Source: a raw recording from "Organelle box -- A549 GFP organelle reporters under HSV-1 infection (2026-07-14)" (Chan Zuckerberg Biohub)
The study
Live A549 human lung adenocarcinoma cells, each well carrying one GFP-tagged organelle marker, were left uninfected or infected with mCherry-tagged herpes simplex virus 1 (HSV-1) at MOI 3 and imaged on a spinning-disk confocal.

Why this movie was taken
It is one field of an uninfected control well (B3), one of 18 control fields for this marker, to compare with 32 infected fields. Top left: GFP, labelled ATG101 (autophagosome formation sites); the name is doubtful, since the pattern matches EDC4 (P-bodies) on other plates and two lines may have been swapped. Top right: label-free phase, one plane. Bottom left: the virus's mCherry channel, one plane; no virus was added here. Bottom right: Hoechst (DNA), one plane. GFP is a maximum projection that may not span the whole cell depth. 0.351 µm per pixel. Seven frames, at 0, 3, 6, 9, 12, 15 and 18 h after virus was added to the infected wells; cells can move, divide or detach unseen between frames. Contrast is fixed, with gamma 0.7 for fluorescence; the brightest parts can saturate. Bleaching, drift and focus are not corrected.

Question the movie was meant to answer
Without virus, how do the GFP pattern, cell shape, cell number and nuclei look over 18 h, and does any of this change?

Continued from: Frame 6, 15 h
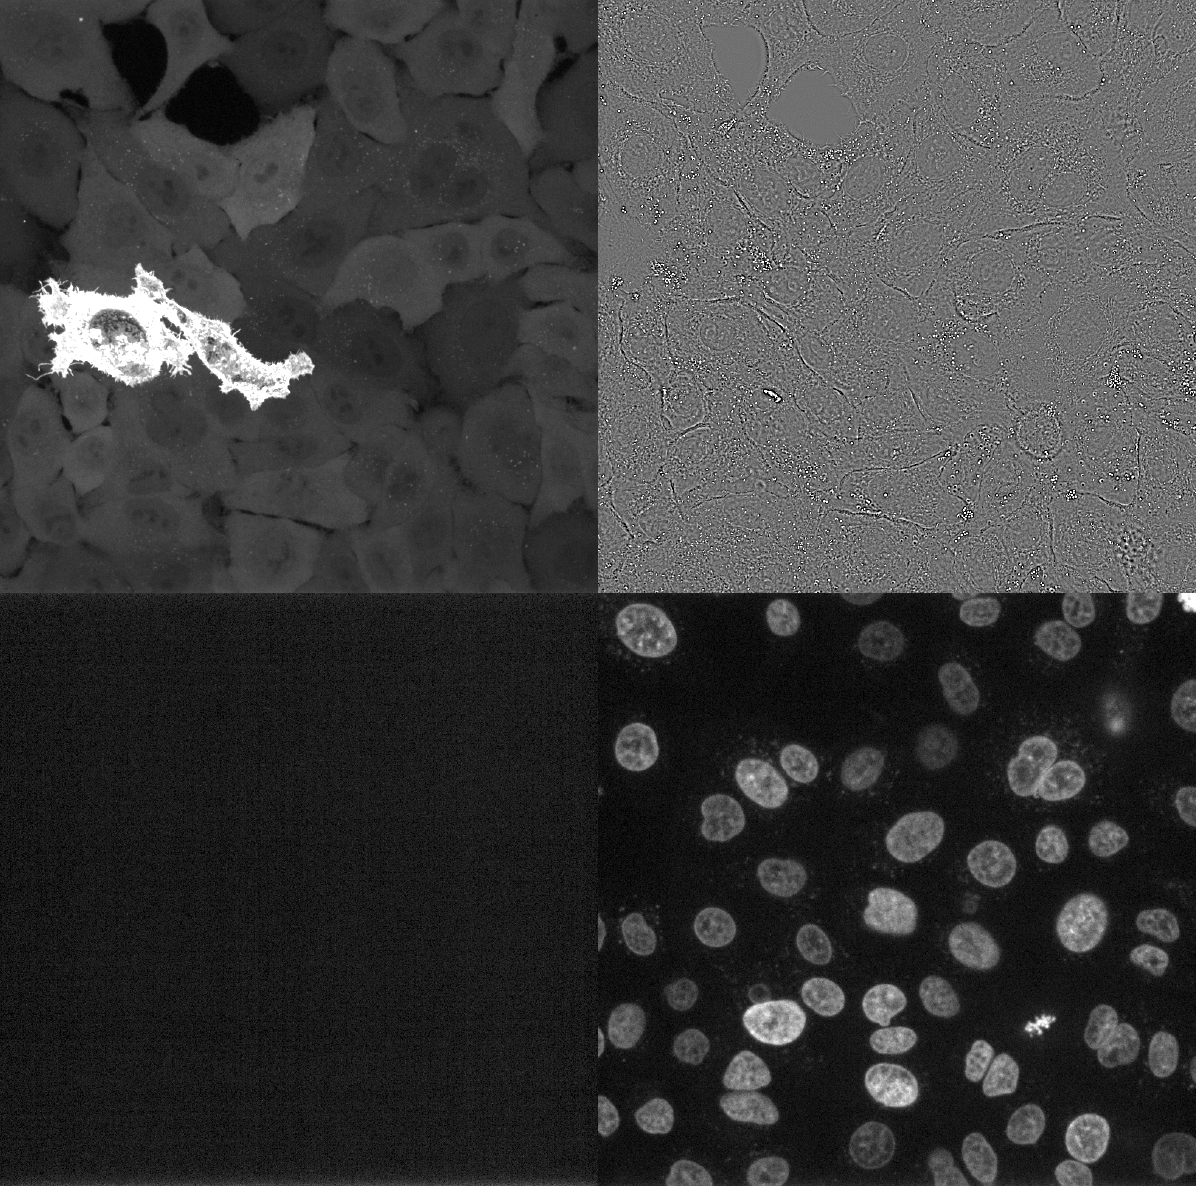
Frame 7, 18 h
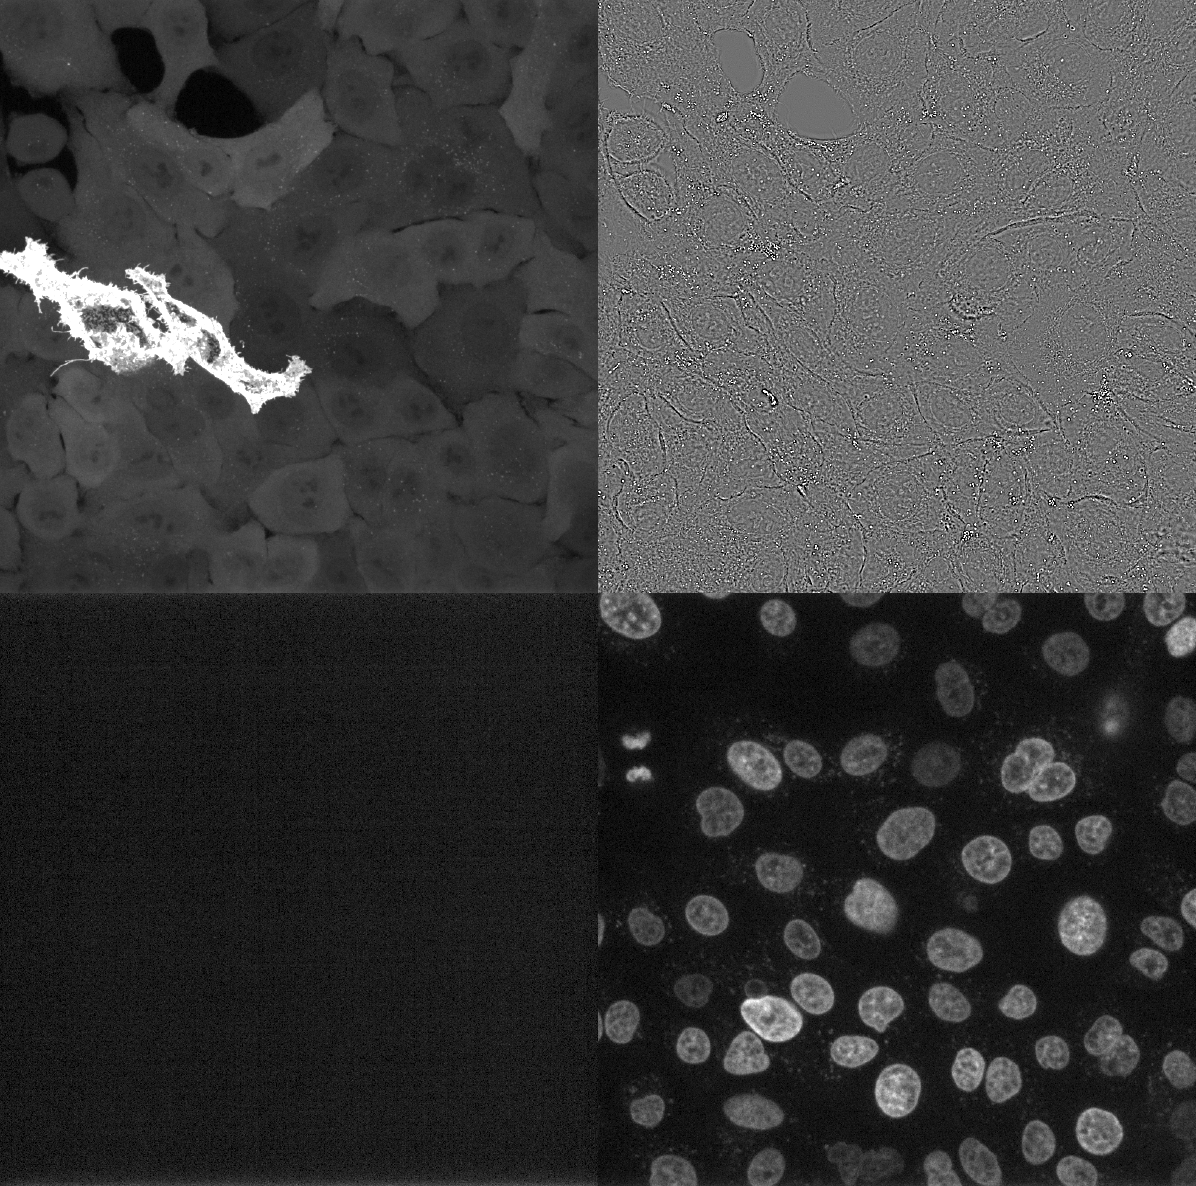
The sheet is still proliferating at the end of the run. The nucleus at the left margin has gone from interphase to two compact, parallel chromosome masses within 3 h. Its cytoplasm is now two rounded cells with a narrow cleft between them, which fits telophase with cytokinesis well advanced; their rounding has opened gaps beside neighbours. At the lower edge a smooth round nucleus has been replaced by two dim, strongly lobed ones in two cells with a border between them, so another division probably passed unseen and its nuclei are still reforming or are misshapen. The prometaphase or metaphase cell from 15 h has given two separated interphase nuclei, confirming that division. The overlapping nuclei of the probable binucleate cell still share one outline, which favours failed cytokinesis.

The bridge between the upper holes has broadened and both holes have shrunk, while brighter cells line the right one as a smooth crescent, probably supported by edge actomyosin.

The larger extreme expresser has stretched to the left margin, so it remains motile.

The remaining puncta still cluster around the three touching nuclei, but their density across the sheet is only about a seventh of that at 0 h, with the diffuse pool unchanged. The corpse's DNA remains faint. Without virus, this field shows repeated division, gap closure, limited death and a loss of visible puncta, and the mCherry channel stays empty.

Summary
This A549 sheet fills open space by spreading, migration and division: cell-free area falls from about 19% of the field at 0 h to 2% at 18 h. At 0 h, cells at its upper left edge carry long tails. By 6–9 h, broad lamellae, probably actin-driven, cover most of the gap. At 15 h one cell splits what remains into two holes, and these shrink by 18 h.

Division recurs in every interval. Late-mitotic masses at 0 h become paired interphase nuclei, and a third cell divides unseen by 3 h. A lower-edge pair with a probable chromatin-bridge remnant follows at 9 h, and four cells are in mitosis at 12 h. One of these four respreads around two overlapping nuclei and is probably binucleate at 15–18 h. Another condensed figure at 15 h resolves into two nuclei, while a telophase pair forms at the left margin by 18 h. Mitotic cells round up, probably through cortical tension, and respread within one interval.

Death is limited: one granular corpse shrinks and slowly loses DNA signal, and fragments persist near the punctate cell. The tagged protein stays mainly cytoplasmic, but its small puncta, densest around three touching nuclei, become much sparser. Two extreme expressers remain motile and intact.

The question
The movie answers this partly. Without virus, cells become more crowded: about 50 nuclear profiles at 0 h rise to roughly 70 at 18 h, with movement across the borders included. Most interphase nuclei keep their oval or lobed shapes and texture, but median area falls slightly (about 190 to 170 µm²) and mean Hoechst signal falls by nearly half, perhaps from bleaching or dye dilution. Cell edges change from tailed and open (0 h) to packed and polygonal (15–18 h), with mitotic rounding at 0, 12, 15 and 18 h. The GFP pattern does change: puncta drop from about 29 to 4 per 1000 µm² of cell area, mostly in the first 6 h, while the diffuse signal holds steady. Two other control fields also lose puncta (about 37 to 14 and 32 to 9), so infected wells need time-matched controls. Overall bleaching or loss of expression would dim the diffuse pool too; recovery from handling or nutrient stress, crowding or focus could explain it. P-bodies respond to nutrients and proliferation rate (PMC3534667) and ULK1-complex puncta to starvation (PMC5869855), so the fall does not identify the marker. The empty mCherry channel fits no infection. One field with three-hour gaps cannot give reliable division or death rates or show virus effects.

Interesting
1. A hollow Hoechst ring, about 6 µm wide, stays beside one large nucleus in all seven frames, next to a phase-bright rod; the marker is weaker there than in cytoplasm, most clearly at 15–18 h. It could be a micronucleus or engulfed apoptotic material. The persistence is fairly certain; the identity is not. Lamin B1, cGAS and LAMP1 staining with z-stacks would help separate these.

2. Faint Hoechst specks surround many nuclei, most densely at 18 h, although nuclear Hoechst has dimmed. They could be mitochondrial DNA, dye in lysosomes, or mycoplasma. I am moderately sure of the specks, less sure of the increase, since they nearly vanish at 3 and 12 h when the focus differs. TFAM and lysosome co-staining, plus a mycoplasma PCR, would test this.

3. The two extreme expressers keep spiky edges and one visible nucleus each, with no division seen in 18 h. Excess protein might alter the cortex or slow cycling, though saturation may simply reveal thin protrusions dim in neighbours. Confidence is low with two cells. Membrane dye, shorter exposure and EdU labelling across graded expression would test this.

